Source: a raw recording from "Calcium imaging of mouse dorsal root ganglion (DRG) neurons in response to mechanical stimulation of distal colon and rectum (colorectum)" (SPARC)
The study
The authors record dorsal root ganglia (T12 to S1) kept ex vivo and still connected to the colorectum, to characterise how colorectal sensory neurons respond to mechanical stimuli (distension, mucosal shear) and to chemical ones (acidic hypertonic solution, inflammatory soup), and where those neurons lie.

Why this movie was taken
It is one of many recordings made to survey ganglia and stimuli, not chosen for what it shows. It films the S1 ganglion of a male mouse (14.8 weeks, saline group). VGLUT2 sensory neurons express GCaMP6f (brighter when calcium rises); only a small share serve the colon. The stimulus, read from the file name, is fluid flow along the colorectal lining (20-30 ml/min in the record); its onset is not recorded. Top panel: widefield fluorescence, reduced in size. Bottom panel: same field, aligned, each spot's rise over baseline relative to its surroundings (black none, white 4%), lightly smoothed; it hides field-wide changes, and movement, focus shifts or debris can light it up. 175 frames, one in 12 of 2100, over about 35 s (timing inferred from this mouse's other recordings), so brief events can be missed. Scale not recorded.

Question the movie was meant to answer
Do any neurons in this ganglion change calcium during mucosal shear of the colorectum, and if so which, when and for how long?

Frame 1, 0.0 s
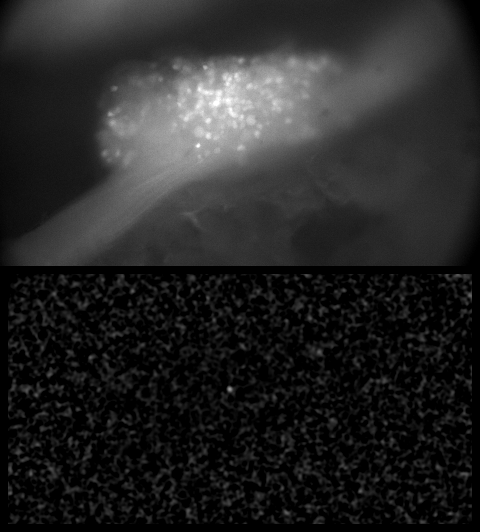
The S1 dorsal root ganglion holds the cell bodies of sensory neurons. Each has a single axon that splits, with one branch running out to the periphery and the other into the spinal cord. Round VGLUT2 somata crowd the ganglion, most densely in its middle, while axon bundles form the smoother, striated trunk leaving at both ends. Only a small share of these neurons serve the colorectum. When flow drags on the lining, their endings there should depolarise through mechanically gated channels. Spikes then travel to the ganglion, where they can invade the soma and open voltage-gated calcium channels, so GCaMP6f brightens for as long as calcium stays raised. The test is whether any somata do this during shear.

At the start the population looks quiet. Many somata are bright, but that resting brightness probably reflects indicator level, resting calcium and depth more than firing. Against baseline, one soma-sized spot in the crowded middle stands out, with a much weaker, broader patch toward the far end of the cell cluster. The first may be a neuron whose calcium is raised. However, the spot is about as bright relative to its neighbours in another recording of this same field, made during distension, so this may be its ordinary level. With stimulus onset unrecorded, I cannot call it a shear response.

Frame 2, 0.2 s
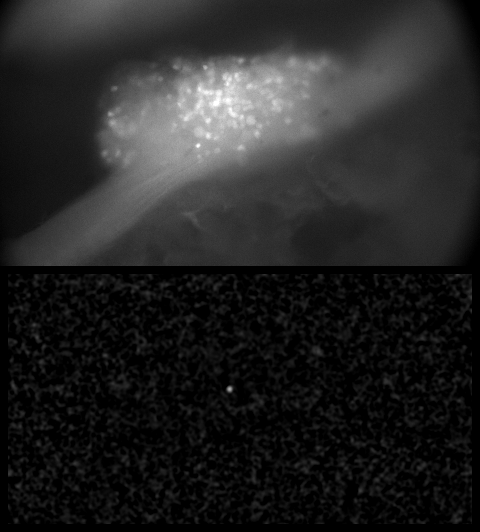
The same cell in the crowded middle of the ganglion keeps its signal above baseline, and the rest of the population stays quiet. Its soma-sized spot stays in place and stands out at least as clearly as before, so a single-frame noise flicker is now unlikely. In intact mouse ganglia, somatic GCaMP6f takes 1-2 s to return to baseline after a spike (PMC6513768), so 0.2 s of persistence cannot separate a soma clearing calcium after a recent burst from one still being topped up by spikes. A cell simply sitting at its usual brightness, or a steady local focus offset, would look the same.

The weaker patch toward the far end of the cell cluster is still faintly there, too close to background to count as a second active cell. The speckle elsewhere has dimmed, which is probably noise and not a fall in neuronal activity. No new soma has joined, so nothing yet ties this signal to shear.

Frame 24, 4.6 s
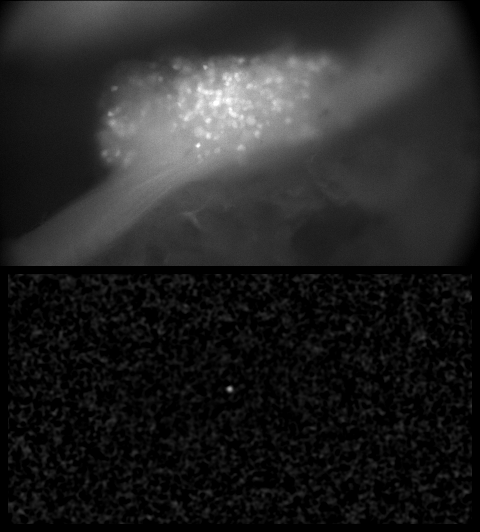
A second neuron, a few soma widths from the persistent one, probably fired one or a few spikes during this interval. Its soma-sized signal was absent at 1.6 s, peaked near 2.8 s at about 3% above its own resting level and was gone by 3.8 s. Spikes opening somatic calcium channels, followed by pumping and buffering, would do this; in intact mouse ganglia single spikes usually raise GCaMP6f by more than 3%, with recovery in 1-2 s (PMC6513768). Its neighbours did not change with it and the ganglion was mechanically still, which argues against a focus shift. The same spot gives similar transients in a distension recording of this field, so this neuron is probably active without shear.

The first neuron held its signal to 4.6 s with no clear decline, too long for one earlier burst. The far-end patch waxes at 2.6 and 3.8 s and fades by 4.6 s, but it is broader than a soma and still does not count as an active cell.

From about 4.2 s the whole ganglion starts to be nudged slightly. In this mouse's distension recordings the ganglion also moves in steps that fit the pressure steps, so this may mark flow starting; if so, the transient came before it.

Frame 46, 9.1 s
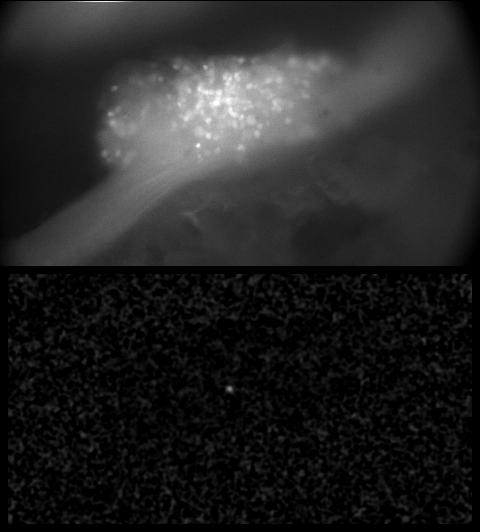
The first neuron keeps its signal to 9.1 s, and no other soma in the ganglion has visibly joined it. Its spot has stayed in place throughout, flat for about six seconds and slightly weaker by the end. A single burst should clear in 1-2 s with GCaMP6f (PMC6513768), so this is not one burst decaying. Continuing low-rate firing, with calcium entry roughly matching pumping, would fit; so would slow release from internal stores or a cell in poor condition. But I have not seen this signal rise, and the cell is about as bright in another recording of the same field, so it may be at its ordinary level.

The second neuron shows no repeat of its brief transient, so it is not evidently firing in regular bursts, although short events could fall between frames.

The ganglion is still being jolted, and by about 7 s the jolts recur roughly every 0.6 s as sampled here. Pulsed flow through the attached colorectum could pull on it this way, but the pump is not in view. If flow is running, it has not recruited any new cells.

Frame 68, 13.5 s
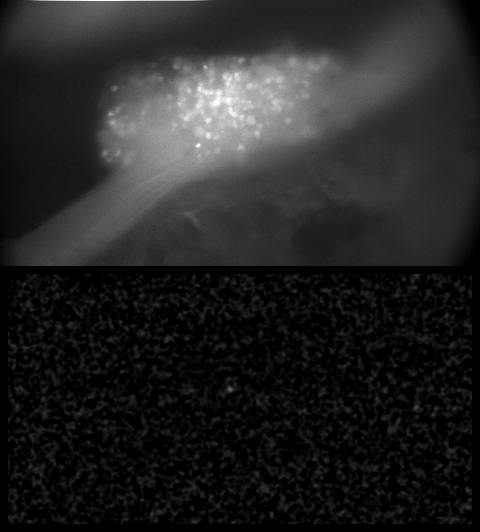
The second neuron, a few soma widths from the persistent one, has probably fired again. Its signal starts to rise at about 9.8 s, peaks at 10.5 s and is gone by 11.7 s, in exactly the place of the first transient, while the persistent neuron beside it does not change with it, so a local focus shift is unlikely. This is therefore one cell giving brief calcium transients separated by seconds of quiet, which fits sparse, ongoing firing. Two events do not establish a rhythm, and the first came before the ganglion began to move, so flow is not needed to explain them.

The first neuron's signal is falling: by 13.5 s it has lost about a quarter to a third of its early excess. So slow a decline is unlike pumping after a burst. It would fit a falling firing rate, resting calcium slowly dropping, or gradual focus drift at that cell. The jolts every 0.6 s continue, yet no wider group of neurons has been recruited, so neither signal can be tied to shear.

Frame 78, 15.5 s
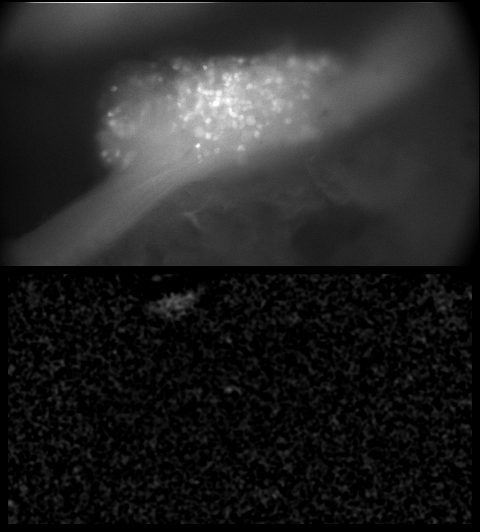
No additional neuron has visibly responded. The faint patch of apparent brightening that arises at 15.5 s lies just outside the ganglion, in the dark gap beside the dense middle of the cell cluster, where no somata are visible. It is many soma widths across, ragged and without round cell outlines, so it does not look like sensory neurons firing together. Out-of-focus material drifting in the bath, or a shift of the neighbouring tissue, is likelier. Flow through the colorectum might disturb the preparation this way, but that is a guess, and the patch cannot be used to date the start of shear.

Within the ganglion, the first neuron's signal keeps falling slowly and is now down by roughly a third or more from its early level. That steady drift over many seconds is unlike spike-driven transients. The second neuron shows only a faint rise around 15.1 to 15.5 s, too small to count as a burst, which fits sparse, irregular firing better than a sustained response to shear.

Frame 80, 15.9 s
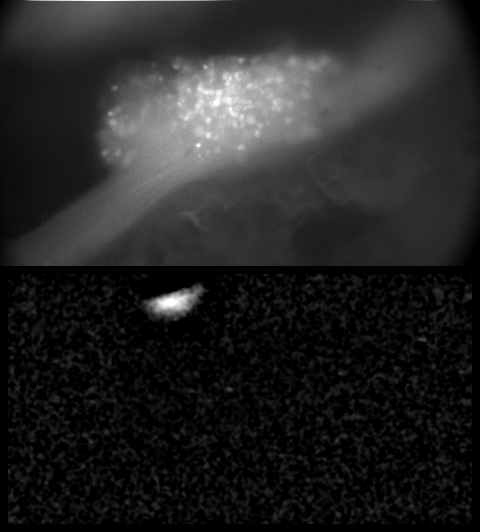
The ganglion's neurons still show no recruited response. The large change is the patch outside it, which passes from faint to the top of the 4% scale within 0.4 s. It has filled in as one smooth, slanted wedge with no soma outlines, in the dark gap between the cell cluster and the blurred neighbouring tissue. That tissue's edge dims by about 8% just where the gap beside it brightens by about 13%. Light is therefore being spread from bright tissue into dim gap, either by something out of focus passing over the edge or by the edge itself shifting. Because the gap is dim at rest, a little stray light makes a large percentage rise, so its strength says nothing about calcium.

The first neuron remains faintly raised, and the somata elsewhere in the ganglion stay in place. The patch also lifts the local reference level, so a small calcium rise in the somata nearest to it could be hidden.

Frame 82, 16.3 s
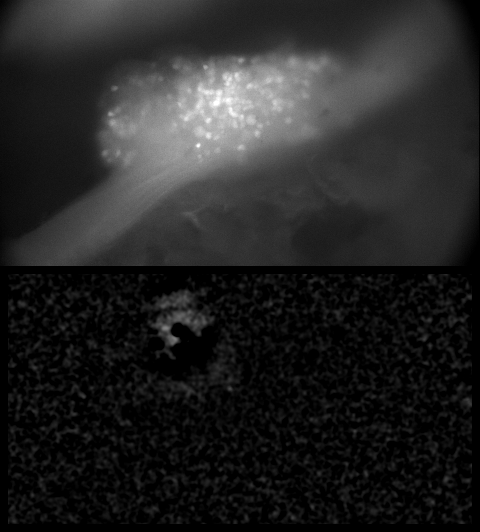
The sensory neurons along the ganglion edge have probably not changed their calcium; something out of focus has moved over them. The wedge fills the gap until 16.1 s, and by 16.3 s the disturbance lies on the ganglion margin, with rounded dark areas where edge somata lie and brightening between them. Fluorescence there drops by about 4% in many cells at once. Signal falling at bright somata while rising between them fits blurring or refraction, which spreads each soma's light into its surroundings. Resting neurons have little calcium to lose, and GCaMP6f would not usually dim in several neighbours together within about 0.2 s.

This advance onto the ganglion makes drifting material, perhaps a droplet or bubble, likelier than shifting tissue. It jumped about four soma widths or more in one step, at the same moment as one of the ganglion's recurrent jolts, so pulses in the bath or gut may be pushing it. The first neuron remains faintly detectable but now lies near the rim, so neither its signal nor the covered cells can be read reliably for now.

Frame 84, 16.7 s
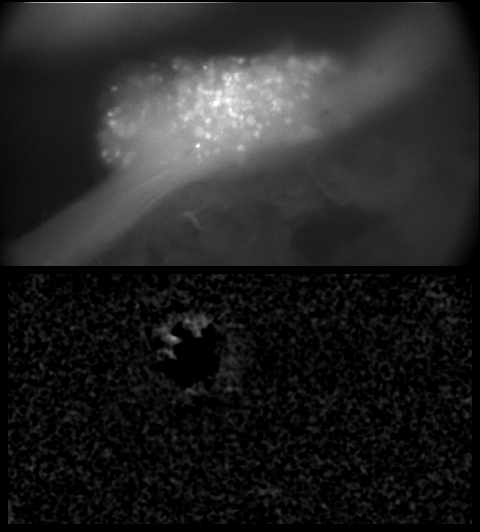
The sensory neurons still show no recruited calcium response; the disturbance now rests on the ganglion edge. The brightening out in the gap has gone, and the dark area over the edge somata stays in nearly the same place from 16.3 to 16.7 s, dimming those cells by 4 to 5%. An object pausing there between pushes explains this better than inhibition of a group of neurons. The bright fragments beside the shadow are irregular and fit between somata, so they are probably spread or refracted light, not firing cells.

The first neuron, at the shadow's deep border, is now barely distinguishable. That loss cannot be read as falling calcium, and bursts in the covered cells, possibly including the second neuron, could be missed.

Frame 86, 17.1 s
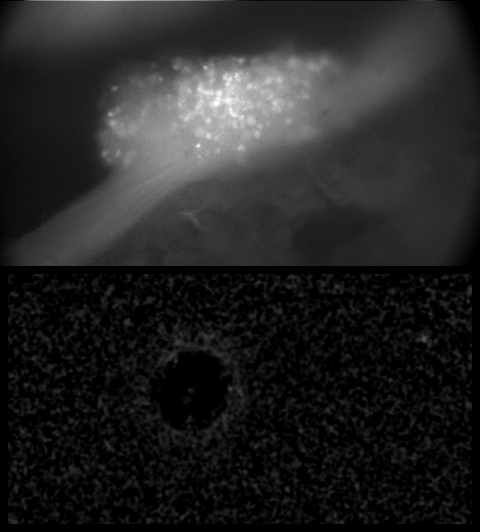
The sensory neurons still show no recruited response. The ganglion is instead crossed by a shadow, which jumps from the cell-rich edge into the middle of the ganglion between 16.7 and 16.9 s and then holds its place. Behind it, the edge somata recover most of their brightness within 0.2 s and the bright fragments between them fade. That quick recovery supports the view that their light was blocked or bent, not that their calcium fell. By 17.1 s the shadow is a nearly round disc about ten soma widths across that removes 4 to 5% of the light from soma cluster and adjoining axon bundles alike. Neuronal inhibition would not respect such an outline, so a defocused bubble, droplet or particle is now strongly favoured.

The first neuron cannot be separated from the rim, so its calcium remains unknown. A small faint spot at 16.9 and 17.1 s lies over the far axon trunk, where no somata are visible; it has flickered in that place since early in the recording, so it is probably a fixed mark shown up by movement. Neither feature dates the onset of shear.

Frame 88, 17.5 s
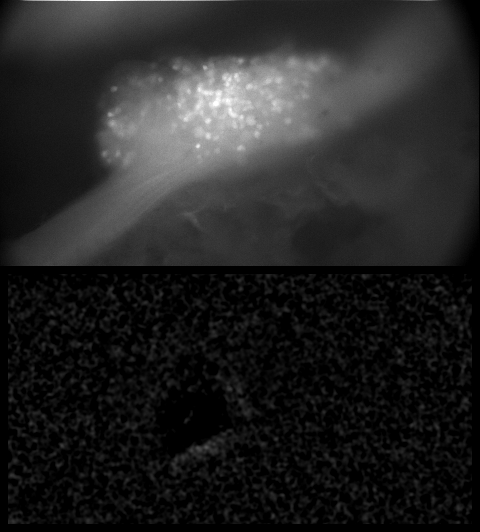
The sensory neurons still show no recruited calcium response as the object crosses toward the far side of the ganglion. Its shadow holds until 17.3 s and by 17.5 s has jumped from the middle onto the junction of cell cluster and axon trunk. The cells left behind return to about baseline, again fitting temporarily blocked or bent light better than inhibition.

By 17.5 s a slanted bright band has appeared along the trunk's far margin, where no somata are visible, and the shadow ends in a straight edge there. The fluorescence itself hardly rises in that band; it only looks bright beside the dimmed trunk, because the map compares each place with its surroundings. The band is therefore not calcium in axons.

The first neuron does not stand out in the clearing middle of the ganglion, but the faint rim is still close, so I cannot say that its calcium has fallen. The spot over the far trunk has faded again. Shear onset remains undated.

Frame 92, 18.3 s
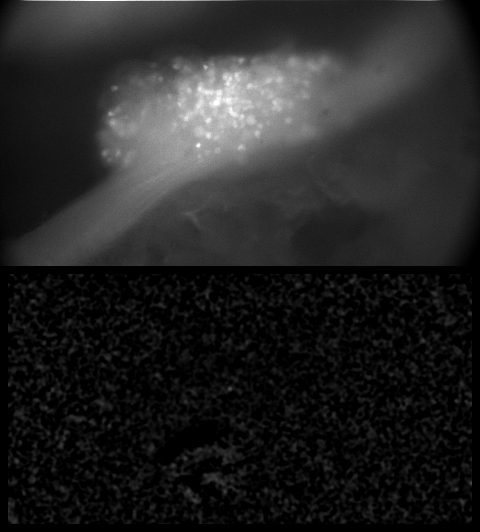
A single neuron in the crowded middle of the ganglion again stands out as the drifting object moves off. Its soma-sized spot emerges from the object's rim at 17.7 s, is clearest at 17.9 s, and stays in place at 18.1 and 18.3 s while the rim around it fades. Light bent by a moving rim should have moved on with it, so the spot belongs to the tissue. Its position is that of the first neuron, so that cell's slowly falling signal was masked, not ended. The peak at 17.9 s coincides with the rim's extra light, and the level at 18.3 s fits the earlier decline, so this is not a new burst.

Over the axon trunk, the shadow shrinks to a slanted sliver, with apparent brightening beyond the trunk's far margin that is mostly a contrast with it. The lower somata return to about baseline, again arguing against inhibition. No wider group of neurons has been recruited, so nothing marks a shear response.

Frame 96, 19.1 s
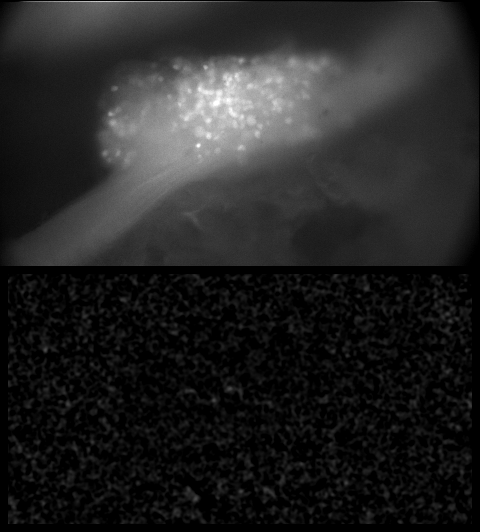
As the drifting object's effect ends, the second neuron begins a new calcium transient. A soma-sized spot at its position is just detectable at 18.9 s and clear by 19.1 s, while the cells the object had covered show no group response. This cell fired sparsely before the object came, so its firing now is probably part of that ongoing activity and not a reaction to the object or to flow. The shadow over the axon trunk persists to 18.5 s and is gone by 18.7 s, with recovery too quick for neurons released from inhibition.

The first neuron's spot is now weak, close to the noise at 18.7 and 18.9 s and faint again at 19.1 s. Its average continues the slow decline, and the flicker is probably jolting of the tissue. Small arc-like fragments nearby at 18.5 and 19.1 s recur at the same places in other recordings from this mouse, even with the ganglion in a different position, so they are dust on the optics shown up by movement and not cells. No recruited group marks a shear response.

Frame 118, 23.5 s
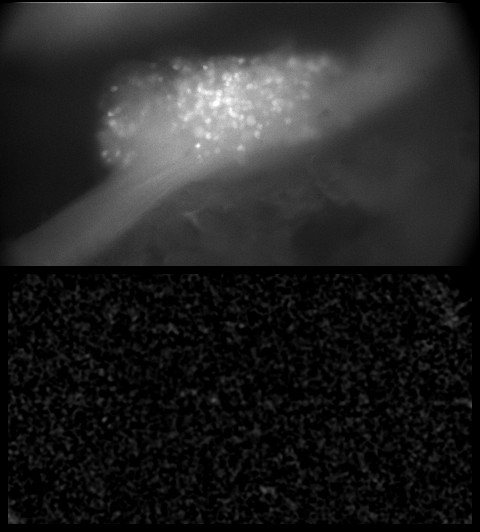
The second neuron is the active cell here. Its transient peaks at 19.5 s, about 3% above rest, and decays into the background by about 21 s; a new one begins at 23.1 s and is near its peak at 23.5 s. A rise within a second and a fall over one to two seconds fit a few spikes followed by calcium clearance. The gaps between its transients now range from about four to nine seconds, so it fires irregularly, and nothing else in the ganglion fires with it.

The first neuron's spot, a few soma widths away, continues to fade and is barely above noise by 23.5 s.

One cell at the cell-rich edge brightens weakly by about 21 s, is clearest around 22 to 23 s and is weaker at 23.5 s. It could be a few spikes, but it sits at a bright soma on the margin, where the continuing jolts would also light an edge, and the same margin lights up with movement in the distension recording. No group of neurons has been recruited, so nothing marks a shear response.

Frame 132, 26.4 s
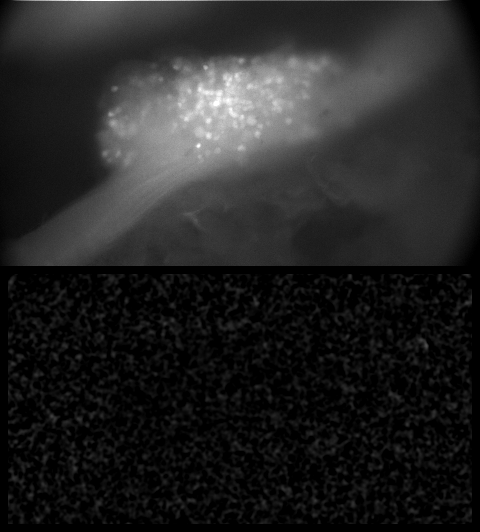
The second neuron's transient ends: it peaks at 23.5 to 23.7 s and is back in the background by about 24.3 s, again a brief event in one cell. No other soma shows a clear calcium rise through 26.4 s. The first neuron's spot sinks into the noise by about 25 s. Its decline has been steady over many seconds with no step or burst, so it probably reflects a slow change at that cell or in focus, and not the end of a shear response.

Weak flecks along the cell-rich edge between 24.1 and 26.1 s, strongest near 25.3 s, spread into a short row along the margin. That fits small shifts of bright somata better than one cell firing. A small arc over the far axon trunk at 26.4 s, where no somata are visible, lies where a spot has flickered before, so it is probably a fixed mark.

The jolting that began around 4 s continues until about 26.3 s. If it reflects flow, many seconds of shear have recruited no detectable group of neurons in this plane.

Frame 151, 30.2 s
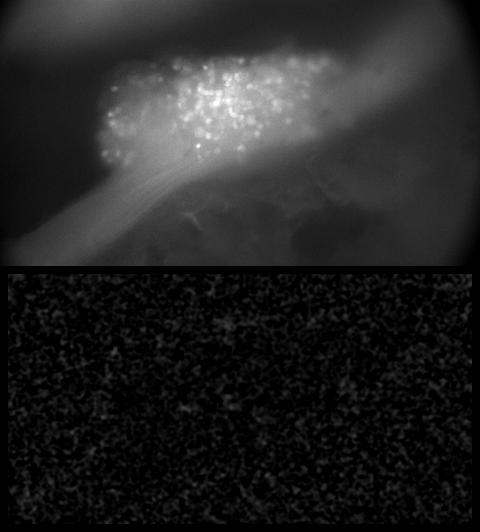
The ganglion's sensory neurons show no clear calcium transient through 30.2 s, and its regular jolting has stopped. From about 26.5 s the tissue is displaced much less often and settles into a new, nearly steady position. If the jolting was driven by flow, flow probably ended here, about 22 s after it began; in a T12 ganglion recorded during the same kind of shear, the tissue also stayed displaced for about 22 s. No neurons fire in response to the change.

The flat, curved flecks that appear near the lower part of the soma cluster are arcs of rings that sit in the same places in other recordings from this mouse, so they are dust on the optics and not cells. A short row along the upper margin fits bright edge somata slightly displaced. A diffuse patch over the axon trunk, where no somata are visible, is no calcium signal either.

The second neuron shows only a faint rise near 29.0 s, too weak to count. The first neuron's place finishes dimming by about 28 s, roughly 5% below where it began. A small spot at 30.2 s near a bright soma at the end of the cluster is one frame at this strength, not an event.

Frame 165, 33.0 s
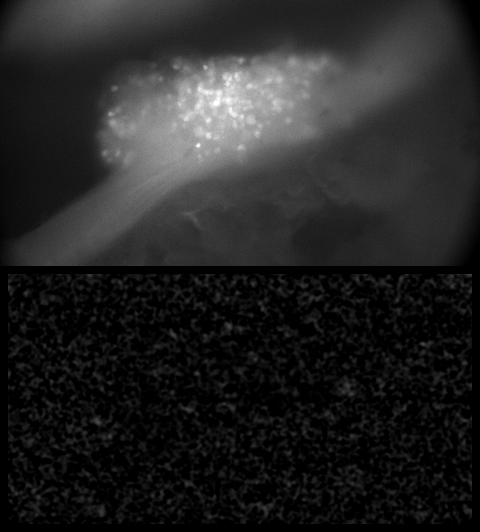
The ganglion's sensory neurons remain at rest, with no clear calcium transient between 30.2 and 33.0 s. The candidate at the end of the cell cluster is gone by 30.6 s and does not build, so it was probably noise or slight movement. A different faint spot at 33.0 s is equally unproven.

Two thin, curved flecks persist, most distinct around 30.6 to 32.0 s. Somatic calcium should fill a round cell body; these are arcs of dust rings fixed on the optics, made visible because the tissue has settled in a slightly different position. The upper margin brightens as a short row at 31.6 s, where displaced bright somata would do the same. One upper spot is more compact around 32.0 to 32.6 s and has grown slowly over several seconds; weak sustained firing is possible, but a rise this gradual fits drift of the tissue edge better than spikes.

The second neuron, which gave several brief transients before, is silent, and the first neuron's place stays at its new, dimmer level. Sparse colonic afferents or an insensitive plane could explain why no shear response was seen.

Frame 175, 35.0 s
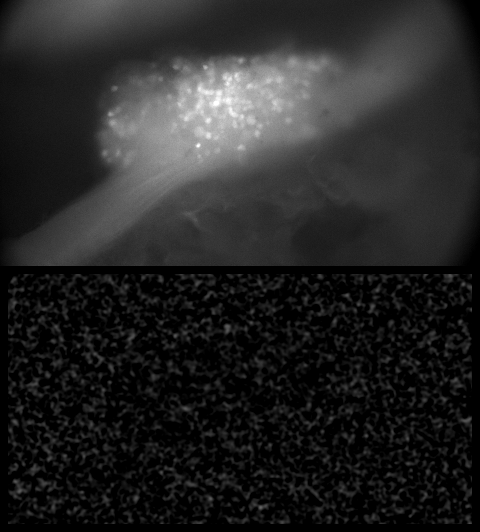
The ganglion's sensory neurons stay quiet to the end of the recording, with no clear calcium transient. The spot at 33.0 s is gone by 33.4 s. The curved dust arcs weaken and strengthen, and the patch over the axon trunk comes and goes, as expected for small movement or focus changes. A compact upper-margin spot persists to 35.0 s; weak sustained firing in one neuron is possible, but the spot is too small to separate from an edge effect. The stronger speckle at 35.0 s also covers soma-free tissue, so it is probably noise, and a faint rise at the second neuron in this last frame cannot be judged.

Overall, the best candidate is that second neuron, with brief transients peaking near 2.8, 10.5, 19.5 and 23.6 s. The first came before the ganglion began to be jolted, and the same cell fires during distension, so its activity is probably spontaneous. The first neuron only dimmed, slowly, by about 5%. Neither can be tied to shear. Without a recorded flow onset, this silence does not show that S1 lacks shear-sensitive colorectal afferents.

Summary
S1 sensory neurons carry signals from the periphery to the spinal cord. Spikes that invade the soma can admit calcium, so GCaMP6f brightens. Most somata showed no detectable calcium rise throughout. One neuron in the crowded middle fired brief, probable bursts peaking near 2.8, 10.5, 19.5 and 23.6 s, each about 2 to 3% and lasting one to two seconds. A second spot a few soma widths away stood above baseline from 0.0 s, stayed flat for about six seconds, then dimmed steadily by about 5% until 28 s. It was never seen to rise. The ganglion lay still until about 4.2 s, was then nudged repeatedly, roughly every 0.6 s once established, until about 26.3 s, and was mostly still afterwards. From about 15.5 to 18.5 s an out-of-focus object, probably a bubble, droplet or particle, crossed the ganglion in steps matching those nudges. It dimmed somata and axon bundles alike, and they recovered behind it, so this was not inhibition. Curved flecks late in the recording are dust rings on the optics. No group of neurons was recruited by 35.0 s.

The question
The movie answers this only partly. One neuron clearly changed its calcium, four times, but probably not because of shear: its first transient came before the ganglion began to move, and the same cell gives similar transients in this mouse's distension recording of the same field, one of them also before movement began. Flow onset is unrecorded, but the nudging from about 4 to 26 s probably marks it: the ganglion moves in four steps during distension, and a T12 ganglion stays displaced for about 22 s during shear. If so, some 22 s of flow recruited no visible cell. The dimming spot also changed during that window, but downward. Sampling skips short events, the object masked cells around 16 to 18 s, and field-wide changes are hidden. In published recordings only about 8% of lumbosacral colorectal afferents lay in S1 (PMC6513768), so a missed response remains possible.

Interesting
First, the mid-ganglion neuron fires irregularly, at intervals of about four to nine seconds, in two recordings with different stimuli. I am fairly confident in the events and that they come from one cell; spontaneous firing, in the soma or its peripheral ending, is likely but untested. An unstimulated recording, then tetrodotoxin or cutting the nerve, would locate the source; tracer injected into the colorectum would show whether it serves the gut.

Second, one round spot dimmed by about 5% over some 22 s, ending about 4% below its level in the distension recording. It could be a neuron whose resting calcium falls, a cell leaving focus, or a particle settling. I cannot choose. A calcium-insensitive second fluorophore would separate calcium from optics.

Third, the ganglion's movement may report the stimulus. It starts and stops once here and steps four times during distension. This is an inference, since neither pump nor gut is in view. Synchronised gut video or a pressure trace would test it, and would also show whether traction on the nerve itself excites neurons.

